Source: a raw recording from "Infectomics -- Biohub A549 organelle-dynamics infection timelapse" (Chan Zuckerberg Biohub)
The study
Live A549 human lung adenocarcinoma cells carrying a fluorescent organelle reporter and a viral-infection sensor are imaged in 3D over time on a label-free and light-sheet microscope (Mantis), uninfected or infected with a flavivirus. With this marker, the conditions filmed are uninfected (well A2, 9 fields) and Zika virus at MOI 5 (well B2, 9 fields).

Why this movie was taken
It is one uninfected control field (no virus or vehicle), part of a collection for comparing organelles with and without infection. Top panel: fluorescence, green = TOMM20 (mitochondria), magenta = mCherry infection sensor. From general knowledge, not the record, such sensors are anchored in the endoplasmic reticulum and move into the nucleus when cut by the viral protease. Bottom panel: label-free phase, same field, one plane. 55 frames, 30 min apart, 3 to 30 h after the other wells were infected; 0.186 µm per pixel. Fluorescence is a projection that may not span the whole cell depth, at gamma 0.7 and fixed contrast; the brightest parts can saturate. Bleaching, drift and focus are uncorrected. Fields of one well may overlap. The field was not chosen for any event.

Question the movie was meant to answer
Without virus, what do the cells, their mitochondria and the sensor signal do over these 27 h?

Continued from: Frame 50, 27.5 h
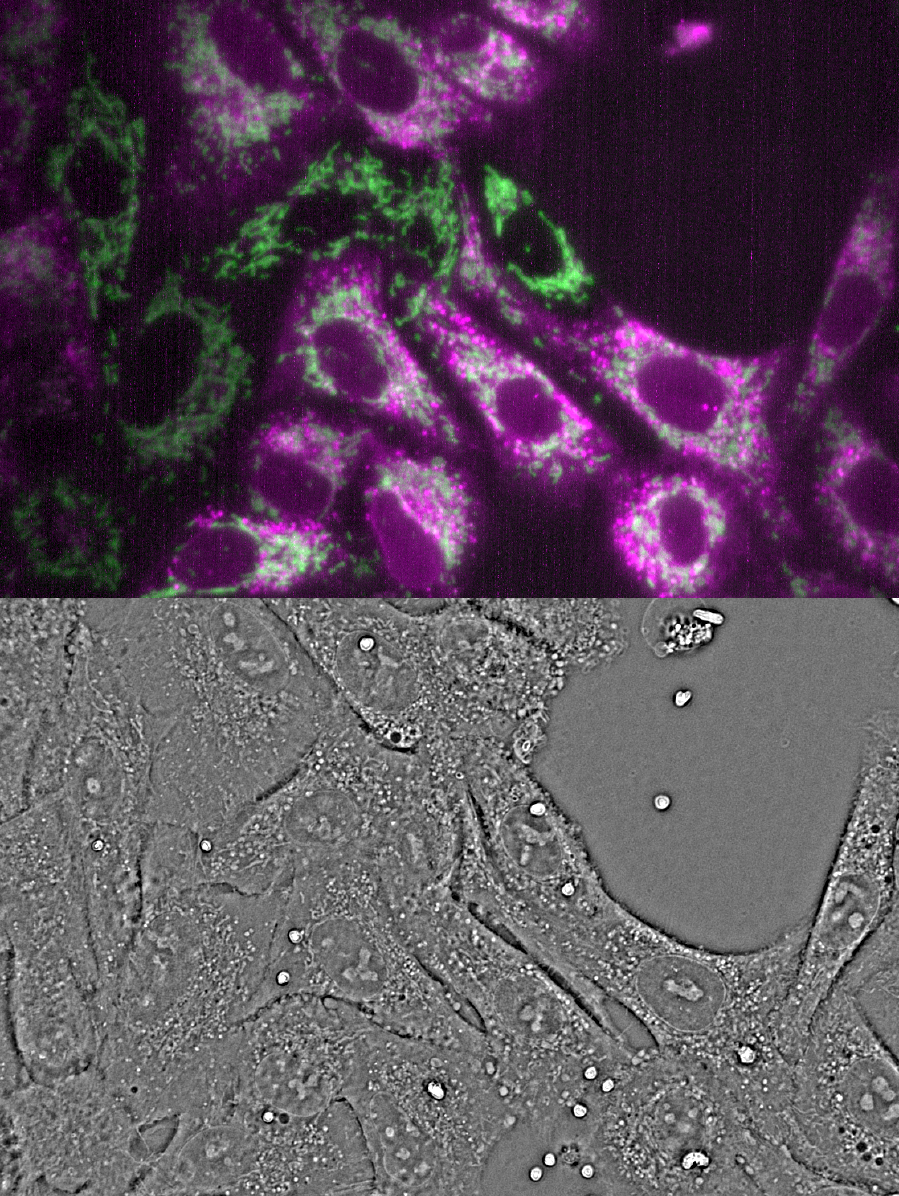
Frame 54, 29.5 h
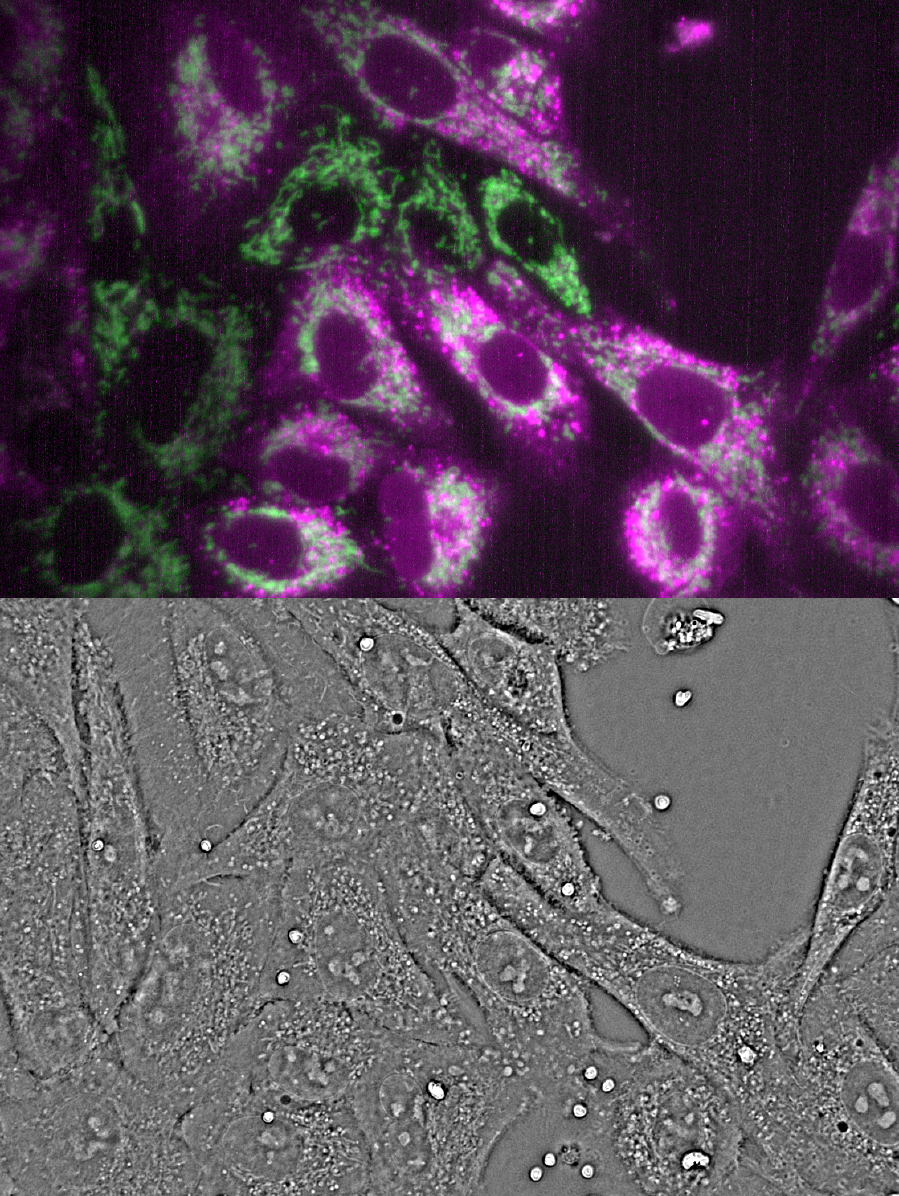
The cell that had been backing toward the top margin repolarises again, this time onto open substrate. A ruffling tip emerges at its border by 28.0 h, advances roughly 30 µm in 1.5 h, fastest before 29.0 h, then narrows to a slender process. Mitochondria fill the base while the far end carries only faint sensor, as expected if actin-driven protrusion precedes organelle transport.

The strand behind it is lost between 28.5 and 29.0 h, so its old rear has let go. Sensor and mitochondria beyond the strand stay in place, beside a blunt end continuous with the cell lining the gap. They probably belong to that neighbour, though a tail fragment left behind is also possible. Two adjacent sensor-poor cells draw their intermingled-looking mitochondria into separate perinuclear baskets, probably as their shapes tighten.

No division is evident here, and nuclear sensor shows no clear gain. The virus-free baseline therefore remains viable, migratory cells with largely tubular, continually rearranged mitochondria, and weak nuclear mCherry that varies between cells without lasting accumulation.

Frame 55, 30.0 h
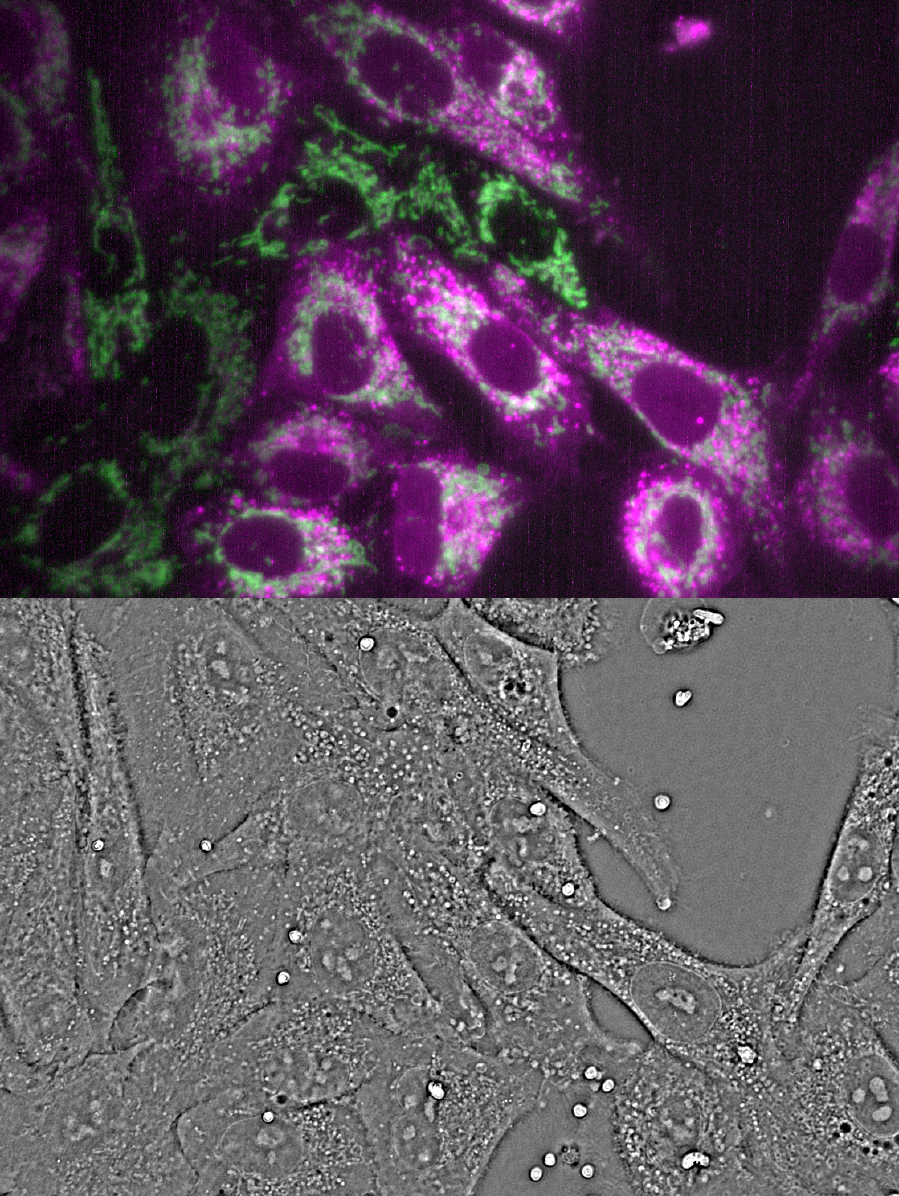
The sensor-poor cells keep rearranging their mitochondria within half an hour. The left one's compact perinuclear basket opens into longer, separated tubules, some reaching several micrometres further into its thin margin away from its neighbours, probably along microtubules. The middle one's basket narrows to an oblique band abutting the left cell's network, so the separation into baskets at 29.5 h was transient. The sensor-bright cell below sends mitochondria and puncta toward that boundary and may be squeezing the middle cell; nuclear turning or overlap in the projection could also explain the narrowing.

The process on open substrate stalls, its tip barely moving and mitochondria still confined to its base, so protrusion and retraction are probably near balance.

No cell rounds or dies here, and interphase nuclei show no clear mCherry gain. The movie closes on its virus-free baseline: at least eight divisions, rapid migration and reversible mitochondrial remodelling, without lasting nuclear sensor accumulation.

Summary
These virus-free A549 cells cycle, migrate and reshape their mitochondria together. At 3.0 h they form small islands; by 24.0–30.0 h they cover most of the substrate. At least eight cells divide, with daughters apparent by about 5.5, 7.5, 9.0, 10.5, 14.5, 15.5, 16.5 and 24.0 h, and a ninth very probably divides at the field's corner by 20.0 h. They usually round on retraction fibres, separate and respread within one or two hours. TOMM20 shows mitochondria shortening in some rounded cells (10.0 and 14.0 h), then gathering around daughter nuclei and extending as tubules, which fits known mitotic fission and later fusion (PMC11977278).

Between divisions, cells protrude, retract and reverse. One migrant covers about 80 µm from about 9 to 11 h. Mitochondria enter many processes, probably along microtubules, and form compact cages in crowded cells and fans in spreading ones. The sensor stays as cytoplasmic haze and perinuclear puncta, with weak nuclear haze. One body that already looked dead at 3.0 h persists, but no cell is clearly seen dying.

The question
This movie answers the question clearly for cell behaviour and partly for the organelle and sensor measurements. Without virus, cells remain viable, divide and migrate (9.0, 14.0, 24.0 h), and their mitochondria stay largely tubular while changing position with shape and division (3.0 against 30.0 h). The sensor shows no lasting nuclear accumulation: nuclear signal stays near half the cytoplasmic level from 3.0 to 30.0 h, and nuclei brighter than their cytoplasm stay at 1–2% of those sampled. In one Zika-infected field they become common, about a quarter, from about 18 h. One cell's nuclear signal rose by about a quarter at 11.5–12.0 h and fell back by 14.0 h, and a dividing cell's sensor distribution changed at 14.0 h and recovered by 16.0 h. Projection cannot separate nuclear sensor from overlying ER, and uncorrected bleaching and focus limit intensity claims. One field gives no well-level rates.

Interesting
1. Sensor absence is inherited. The strongly TOMM20-positive, sensor-poor pair at 3.0 h produces sensor-poor daughters, and such cells remain at 30.0 h. Silencing or loss of the construct is likely; I am confident of the inheritance, not the cause. PCR for the construct and HDAC inhibition would help separate them. Such cells could be false negatives if infected.

2. Bright sensor puncta per sensor-positive area are about 1.5 times denser at 30.0 h than at 3.0 h, after a dip around 14–22 h; two other uninfected fields show a smaller rise and the same dip. TOMM20 dims over the same dip, so focus or illumination contributes, and puncta scaled to overall sensor brightness hardly change. Lysosomal mCherry build-up, which survives degradation there (PMC3931630), stronger expression or optics could explain it. LAMP1 staining, a constant reference signal and unilluminated controls would test it.

3. Seven of the eight clear divisions finish by 16.5 h. Crowding may slow the cycle, or cells may have been partly synchronised by plating; light stress or chance is also possible. Confidence is low in one field, and another uninfected field still shows a rounded cell at 30.0 h. FUCCI reporters, lineage tracking and different seeding densities or light doses would distinguish these.

